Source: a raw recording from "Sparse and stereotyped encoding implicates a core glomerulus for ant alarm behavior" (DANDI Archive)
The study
The authors image odour-evoked calcium responses in living clonal raider ants (Ooceraea biroi) that express GCaMP6s in olfactory sensory neurons, whose axons end in the glomeruli of the antennal lobe. They ask how alarm pheromones are represented across glomeruli and how alike this is between individuals; general odorants and a paraffin oil control are also tested.

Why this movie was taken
It is one of many single-odour recordings, not chosen for what it shows. A worker 97-104 days into adulthood received the alarm pheromone 4-methyl-3-heptanone (48%) from 2.3 to 7.3 s. Right antennal lobe; up is lateral, right is anterior, but the picture may be rotated or mirrored. Left panel: GCaMP6s fluorescence, brighter as calcium rises, with dim planes brightened. Right panel: largest rise among planes over the first two volumes, black 0% or less to white +201%; falls are not shown. Two-photon, 40 volumes over 0-47.18 s, about 1.2 s apart; 0.385 µm per pixel. Maximum projection of 8 of 33 planes (35-140 µm deep), so depths overlap. Sideways shifts were corrected; depth drift and bleaching were not. Movement can cause speckle, patches or bright edges at right.

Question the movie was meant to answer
Does fluorescence change in the antennal lobe around the odour, and if so where, when and for how long?

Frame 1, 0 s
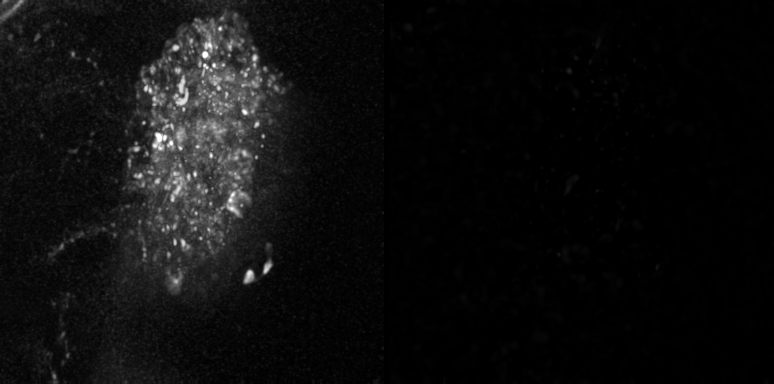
The antennal lobe is at rest, before any odour arrives. It is the ant's first olfactory relay: sensory neurons in the antenna send axons into it, and in insects those sharing a receptor generally converge on the same glomerulus, where they contact projection neurons and local interneurons. Clonal raider ants have about 500 glomeruli, packed here into the elongated, granular neuropil that dominates the field. GCaMP6s is in the sensory neurons, so the signal reports calcium in their axons and terminals, not the output of the lobe. When an odorant opens receptor channels in the antenna, spikes travel down these axons, and calcium entering the terminals drives transmitter release.

At 2.3 s the ant will receive 4-methyl-3-heptanone, an alarm pheromone, to test whether a few glomeruli or many respond, and for how long.

For now, the diffuse glow of the neuropil reflects resting calcium together with how much indicator each axon holds. The bright puncta are probably axonal swellings or dense reporter, and the two compact bodies outside the neuropil could be labelled cells or autofluorescent tissue; neither implies activity. The response map is almost empty, with only faint flecks, as expected because this volume is part of its own baseline.

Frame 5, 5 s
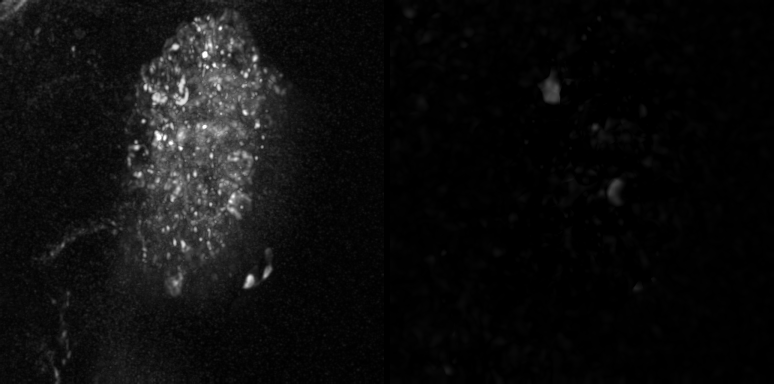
Olfactory sensory axons have begun to respond to the alarm pheromone, and the response is sparse. By 5 s, calcium has risen in a compact patch beside the hook-shaped bright profile, where fluorescence has visibly appeared in formerly dim neuropil. A weaker crescent has risen on the opposite side of the lobe, just next to the cup-shaped structure. Both are compact, as expected if sensory neurons sharing a receptor filled one glomerulus with calcium, though the crescent could be only part of one.

Neither was clear at 4 s, so they emerged between volumes, over a second after the odour command. Odour travel to the antenna and GCaMP6s rise time probably account for much of that lag. Neighbouring landmarks hold their places, which argues against movement for the compact patch. The speckle across the central neuropil is less certain: flecks were already flickering there at 2 s. Most of the imaged neuropil shows no clear rise, although decreases would be hidden.

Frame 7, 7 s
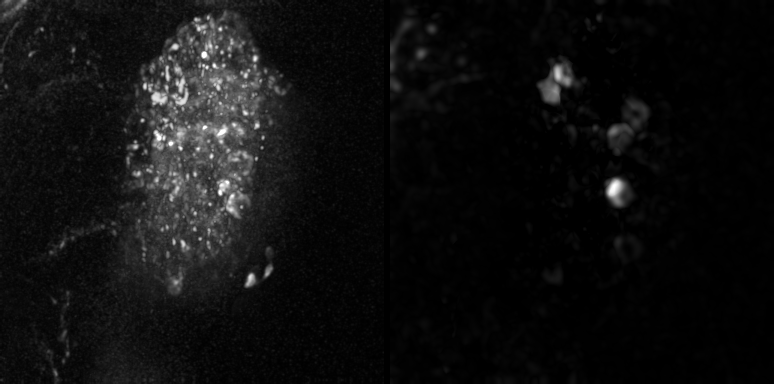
Sensory axons are recruiting more glomeruli while the pheromone is still being delivered, but the response stays sparse. The earlier crescent has filled into a rounded, glomerulus-sized profile beside the cup-shaped structure and is now the strongest responder, with raw fluorescence also brighter there. This supports its having been the leading part of one glomerulus. The first patch brightened by 6 s and has since nearly levelled off, while a separate neighbour joined it and kept rising.

By 7 s, two weaker profiles have emerged where some of the uncertain speckle lay, and a faint ring has appeared farther along the same side. A still fainter patch has appeared near the narrow end of the lobe, only just above the background. The staggered onsets probably reflect receptors of differing sensitivity meeting a rising odour concentration, perhaps with early adaptation in the first patch. The rings could mean that terminals concentrate at the glomerular rim, as in honeybees (PMC4148592), though uneven resting brightness could also produce them.

Faint rises outside the lobe, which appear at 6 s, are ambiguous and may be tissue movement.

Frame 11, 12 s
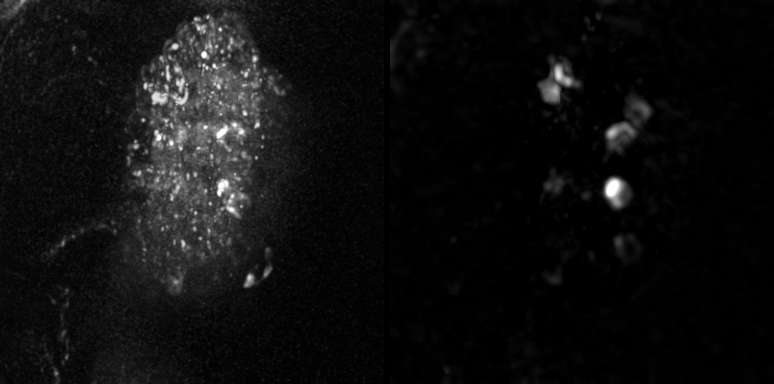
The responding sensory axons keep their calcium high for about 5 s after the odour command ended at 7.3 s. The glomerulus beside the cup-shaped structure strengthens from 7 to 8 s, and part of it then stays at the top of the map's range, so further increases there would be hidden. The first patch reaches its plateau by 8 s, while its neighbour still gains until about 11 s. The faint ring persists. A slow GCaMP6s decay alone should have produced some decline, so calcium entry probably continues in these terminals, perhaps because this concentrated pheromone lingers around the antenna or unbinds slowly from receptors.

The two weaker profiles diverge: the outer one peaks around 8–10 s, then loses about a third of its rise by 12 s, so its axons may already be recovering, whereas the inner one brightens into an arch by 12 s. That last step, and a faint new patch in the central neuropil, appear abruptly with changed raw texture, so a small depth shift may contribute. A small weak spot next to the strongest glomerulus from 8 s could be minor recruitment. Activity has not spread across the imaged lobe. The rises outside it have largely faded, leaving their cause unresolved.

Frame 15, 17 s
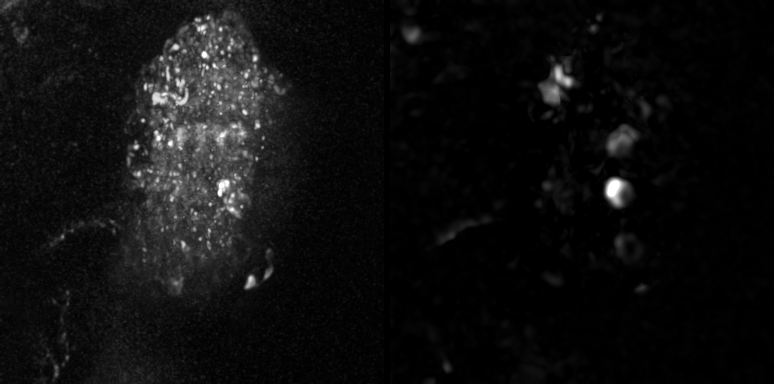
The sensory axons of the strongest glomerulus still hold high calcium about 10 s after the odour command ended. Part of its profile stays at the top of the map's range, so a slow decline there could be hidden, but the first patch and its neighbour are unsaturated and fade by only about a tenth. This strengthens the case for continued calcium entry, probably driven by lingering pheromone or prolonged receptor activation, though the frames cannot separate these.

The outer profile behaves differently: its rise keeps falling from 12 s, to less than half of its peak by 16 s, then halves again by 17 s. Its axons are probably recovering sooner than the others, as weak or briefly driven receptors would allow.

The tissue also moves, which makes the inner profile harder to read. The inner arch becomes a dimmer, more filled profile by 15 s, while a bright structure at the same place fades from the raw image. Meanwhile, a pre-existing strand outside the lobe appears in the map from 15 s and strengthens. Together these favour a depth shift, making the arch's earlier brightening less secure as recruitment. The shift may exaggerate the outer profile's last step, but not its decline before 15 s. The central patch breaks into faint flecks, so it is not a convincing new response.

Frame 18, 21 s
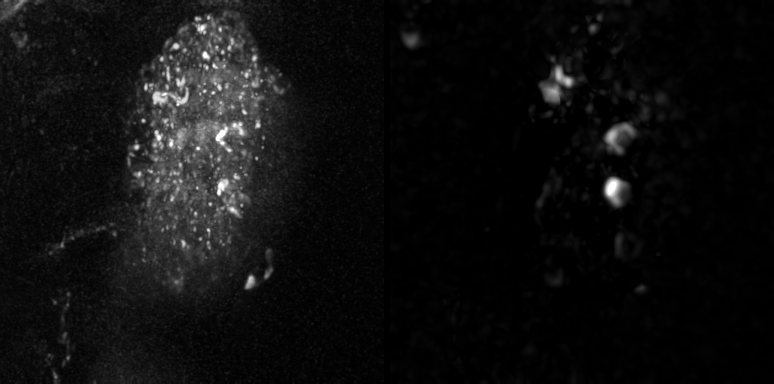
The sensory axons still hold calcium high in the main responding glomeruli, about 13 s after the odour command ended. The first patch and its neighbour barely change. The strongest glomerulus remains partly saturated, but its saturated core loses about two-fifths of its area between 19 and 21 s. That could be early decay, although it happens in the same volume as a tissue shift. The faint ring persists, perhaps a little weaker. The unsaturated plateau continues to favour ongoing calcium entry over slow indicator decay alone.

The inner profile shows no clear new recruitment. It stays filled to 19 s, then becomes a brighter arch at 21 s, just as the bright raw structure there returns and the outside strand drops out of the map. This reversal strengthens the case for a depth shift, with tissue moving back towards its earlier position, though not fully, because another structure outside the lobe stays raised. A rise is visible at the inner profile in both states, so the glomerulus is probably active, though its strength is uncertain. The outer profile does not return with the tissue, which supports real recovery of its axons about 10 s after the odour.

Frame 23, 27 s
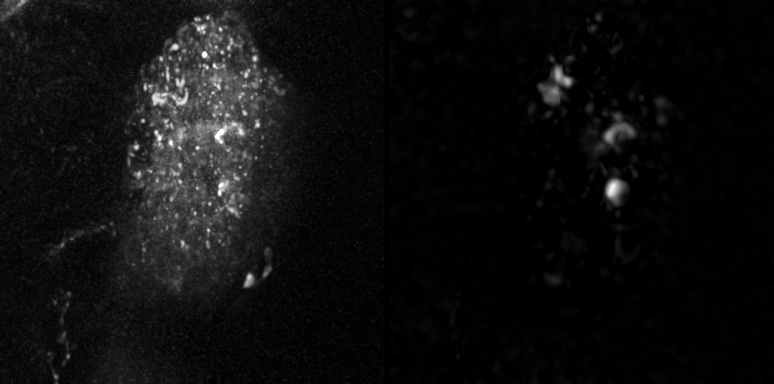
The sensory axons are now slowly losing calcium, although the main glomeruli remain well above baseline about 19 s after the odour command ended. The saturated core of the strongest glomerulus keeps shrinking and is gone by 24 s, supporting the early decay suspected at 21 s. The first patch and its neighbour also dim slightly, and the faint ring fades to a trace. Pheromone probably is clearing from the antenna or its receptors, so calcium entry no longer fully offsets extrusion from the terminals. The raw landmarks are steadier than during the earlier depth shift, which makes recovery more credible, but uncorrected bleaching could add to these modest declines, especially in the weak ring.

The inner arch also dims while its raw structure stays bright, so its terminals may be recovering too. Faint haze beside it is too weak and close to the surrounding flecks to count as recruitment. The response is fading in place, without spreading to other glomeruli.

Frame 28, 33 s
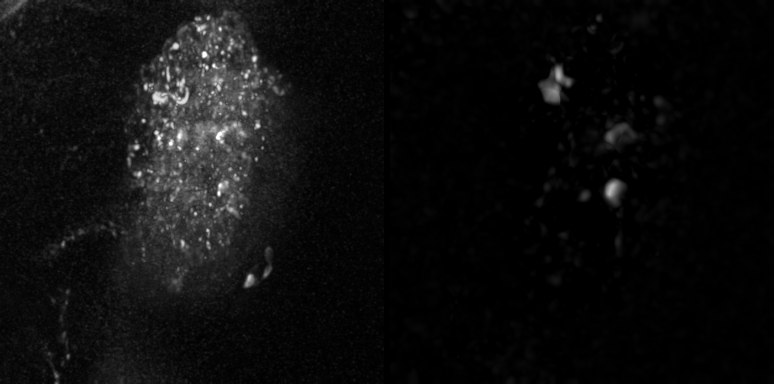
The sensory axons are recovering at different rates in different glomeruli, and the main responders remain well above baseline about 25 s after the odour command ended. The strongest glomerulus has lost about a third of its rise since 27 s and the neighbour of the first patch dims by about a sixth, whereas the first patch itself shows no net decline. Uniform bleaching alone would not easily produce this contrast. If pheromone is clearing slowly, receptors with higher affinity for it could keep driving their axons longer. The first patch's early onset fits that idea, but differences in calcium extrusion from the terminals could do the same.

Most of the strongest glomerulus's loss falls between 27 and 28 s, when the first patch briefly brightens, so a small tissue movement probably sharpens that step; afterwards the decline is slow. The inner arch fades by about as much, to a dim, more filled profile. The bright raw structure there also weakens, so a renewed depth shift may exaggerate its recovery. The faint ring is reduced to an inconsistent streak, and a small spot near the strongest glomerulus at 33 s is too brief to count as recruitment.

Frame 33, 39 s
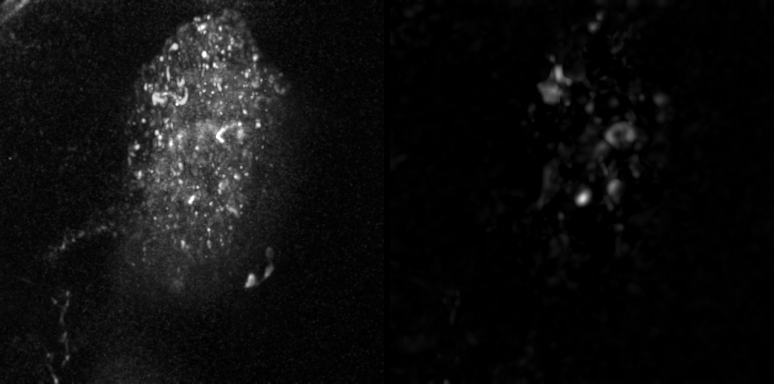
The sensory axons of the strongest glomerulus keep losing calcium about 31 s after the odour command ended, while those of the first patch hold most of theirs. The strongest glomerulus falls by half from 33 to 39 s, volume by volume and without one abrupt step, as expected if odour drive has nearly ended and extrusion is emptying the terminals. The first patch and its neighbour dim only modestly. This widens the difference in recovery between glomeruli, although the cup-shaped landmark beside the strongest one has been fading since much earlier, so slow depth drift or bleaching may add to the fall.

Other changes look like tissue movement. The small spot seen at 33 s persists: it jumps at 35 s, strengthens to about 38 s and holds. A compact bright punctum appears there in the raw image, smaller than the responding glomeruli. It could be late calcium in one terminal or axonal swelling, but a bright swelling moving into the sampled planes is likelier: speckle spreads across the central neuropil in these volumes. The inner arch also returns abruptly at 39 s as a brighter ring alongside its raw structure, again favouring a depth shift over renewed odour drive.

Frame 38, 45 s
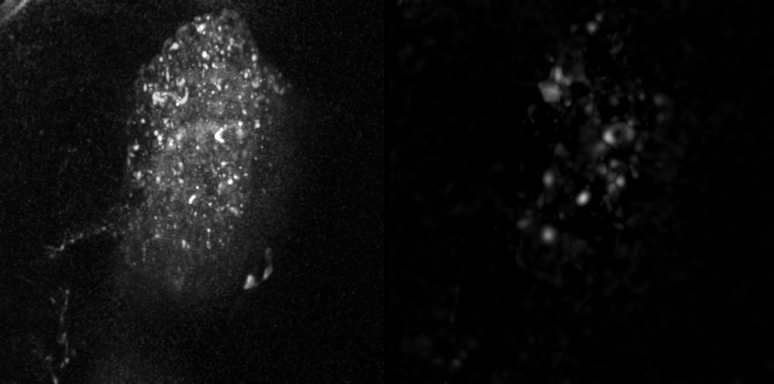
The sensory axons of the first patch and its neighbour still hold calcium above baseline almost 38 s after the odour command ended. The first patch shows no clear decline from 39 to 45 s and the neighbour dims slightly. Their profiles keep their shape, so slow calcium extrusion against weak lingering drive remains the likeliest explanation, with bleaching a possible contributor to the neighbour's decline.

Elsewhere, tissue movement probably dominates. The remnant of the strongest glomerulus gives way to a cluster of small spots at 41–42 s, just as new bright puncta appear there in the raw image. Bright axonal swellings have probably entered the sampled planes. The rounded response itself has largely gone, so these terminals have mostly recovered, but the moment they reach baseline cannot be read.

On the first patch's side of the lobe, a faint streak in the central neuropil condenses into a spot at 40 s, and another appears farther along at 41 s, then holds. These abrupt, scattered steps alongside growing speckle argue against late odour recruitment, though spontaneous firing in a few axons cannot be excluded. The inner arch persists as an uneven ring with its raw structure still bright, so its residual calcium remains uncertain.

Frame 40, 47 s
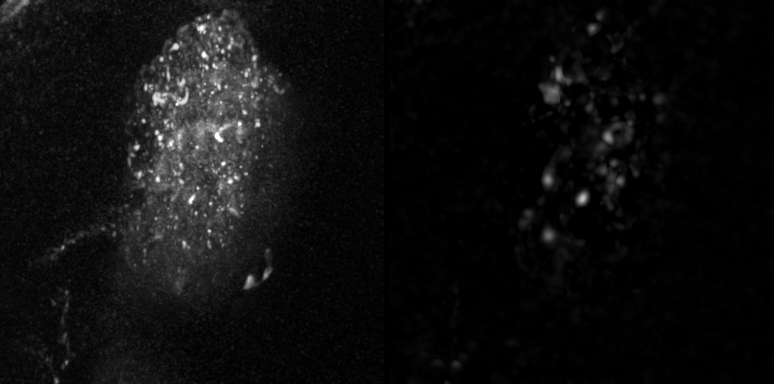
The sensory axons of the first patch and its neighbour have not returned to baseline when the recording ends, about 40 s after the odour command. Both profiles dim little from 45 to 47 s and keep their outlines, so these terminals probably still clear calcium against weak residual drive, although their full recovery time lies beyond this movie.

The inner ring fades from 46 s while its raw structure also shrinks, so a depth shift explains this at least as well as calcium extrusion. The cluster where the strongest glomerulus responded and the compact late spots mostly persist, with one spot gaining a faint tail, which gives no convincing sign of new odour drive.

Overall, the axons responded in a few glomeruli, beginning during the odour. The outer profile recovered within about 10 s of its end, whereas the main responders outlasted it by tens of seconds. Solvent and airflow are unlikely to explain the first patch, because another alarm pheromone, 4-methyl-3-heptanol, given for the same 5 s to the same ant, left it almost unchanged while driving the strongest glomerulus. Without the paraffin oil trial, a contribution elsewhere cannot be excluded.

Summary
Olfactory sensory axons carry odour-driven spikes from the antenna into the antennal lobe, where calcium entry at their terminals drives transmitter release. GCaMP6s reports that input, not the lobe's output. The axons showed no clear response before the alarm pheromone command at 2.3 s. By 5 s, calcium rose in two compact places, and by 7 s in about six glomerulus-sized profiles, one a faint ring, with a barely visible patch near the lobe's narrow end. Most imaged neuropil showed no clear rise. The strongest glomerulus reached the top of the map's range from about 8 s, after the odour. The outer weak profile peaked at 8–10 s and was nearly gone by 17 s. The strongest glomerulus stayed high to about 19 s, fell to half by about 30 s and was close to baseline by 45 s. The first patch and its neighbour were still well above baseline at 47 s.

Tissue movement clouds parts of this. Outside structures come and go at 15–19 s, the inner arch follows its raw structure, and scattered spots appear from about 35 s. Similar late speckle appears in other trials of this ant, so these are probably not new responses.

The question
Largely answered. Fluorescence does change around the odour: it rises in a few discrete glomerular profiles, with none clear at 4 s, the first at 5 s and about six by 7 s. The response lasts about 10 s after the odour in the outer profile, over 30 s in the strongest glomerulus and beyond 47 s in the first patch. A second trial of the same odour in this ant repeats the first patch, the strongest glomerulus and the brief outer response with similar time courses, but the inner arch only weakly. With 4-methyl-3-heptanol in the same ant, the strongest glomerulus responds and the first patch hardly does, so shared airflow and solvent do not explain the first patch. Falls are hidden, only 8 of 33 planes are shown, and the oil control was not examined. Sparse responses fit a related study, where only a small fraction of about 500 glomeruli responded to alarm pheromones (PMC11265976).

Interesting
1. The sensory terminals hold calcium high for over 10 s after the odour command. Lingering pheromone, slow receptor unbinding or prolonged firing could explain it. I am sure of the persistence, unsure of the cause. Measuring odour with a photoionisation detector while recording antennal spikes, across concentrations, would separate these.

2. Glomeruli differ in timing: the outer profile recovers quickly, the strongest decays over tens of seconds, and the first patch hardly decays. Lingering odour alone would not give such different recoveries, so receptor affinity, adaptation or calcium extrusion probably differs. I am fairly confident of the contrast, because it recurs in a second trial and a similar persistent and decaying pair appears in another ant, though drift and bleaching affect the exact rates. Repeated dilution series with faster imaging and an activity-independent red marker would test it.

3. The strongest glomerulus may be the "panic glomerulus, broad" described in these ants (PMC11265976), since it responds to both alarm pheromones here. My confidence is low without registering it to their map, which would test the match.

4. Some responders look like rings or arches, perhaps because sensory terminals concentrate in the outer part of the glomerulus, as in honeybees (PMC4148592). My confidence is low, since uneven resting fluorescence, depth overlap or movement could produce this. High-resolution stacks of labelled axons with a synaptic neuropil stain would show where the terminals lie.

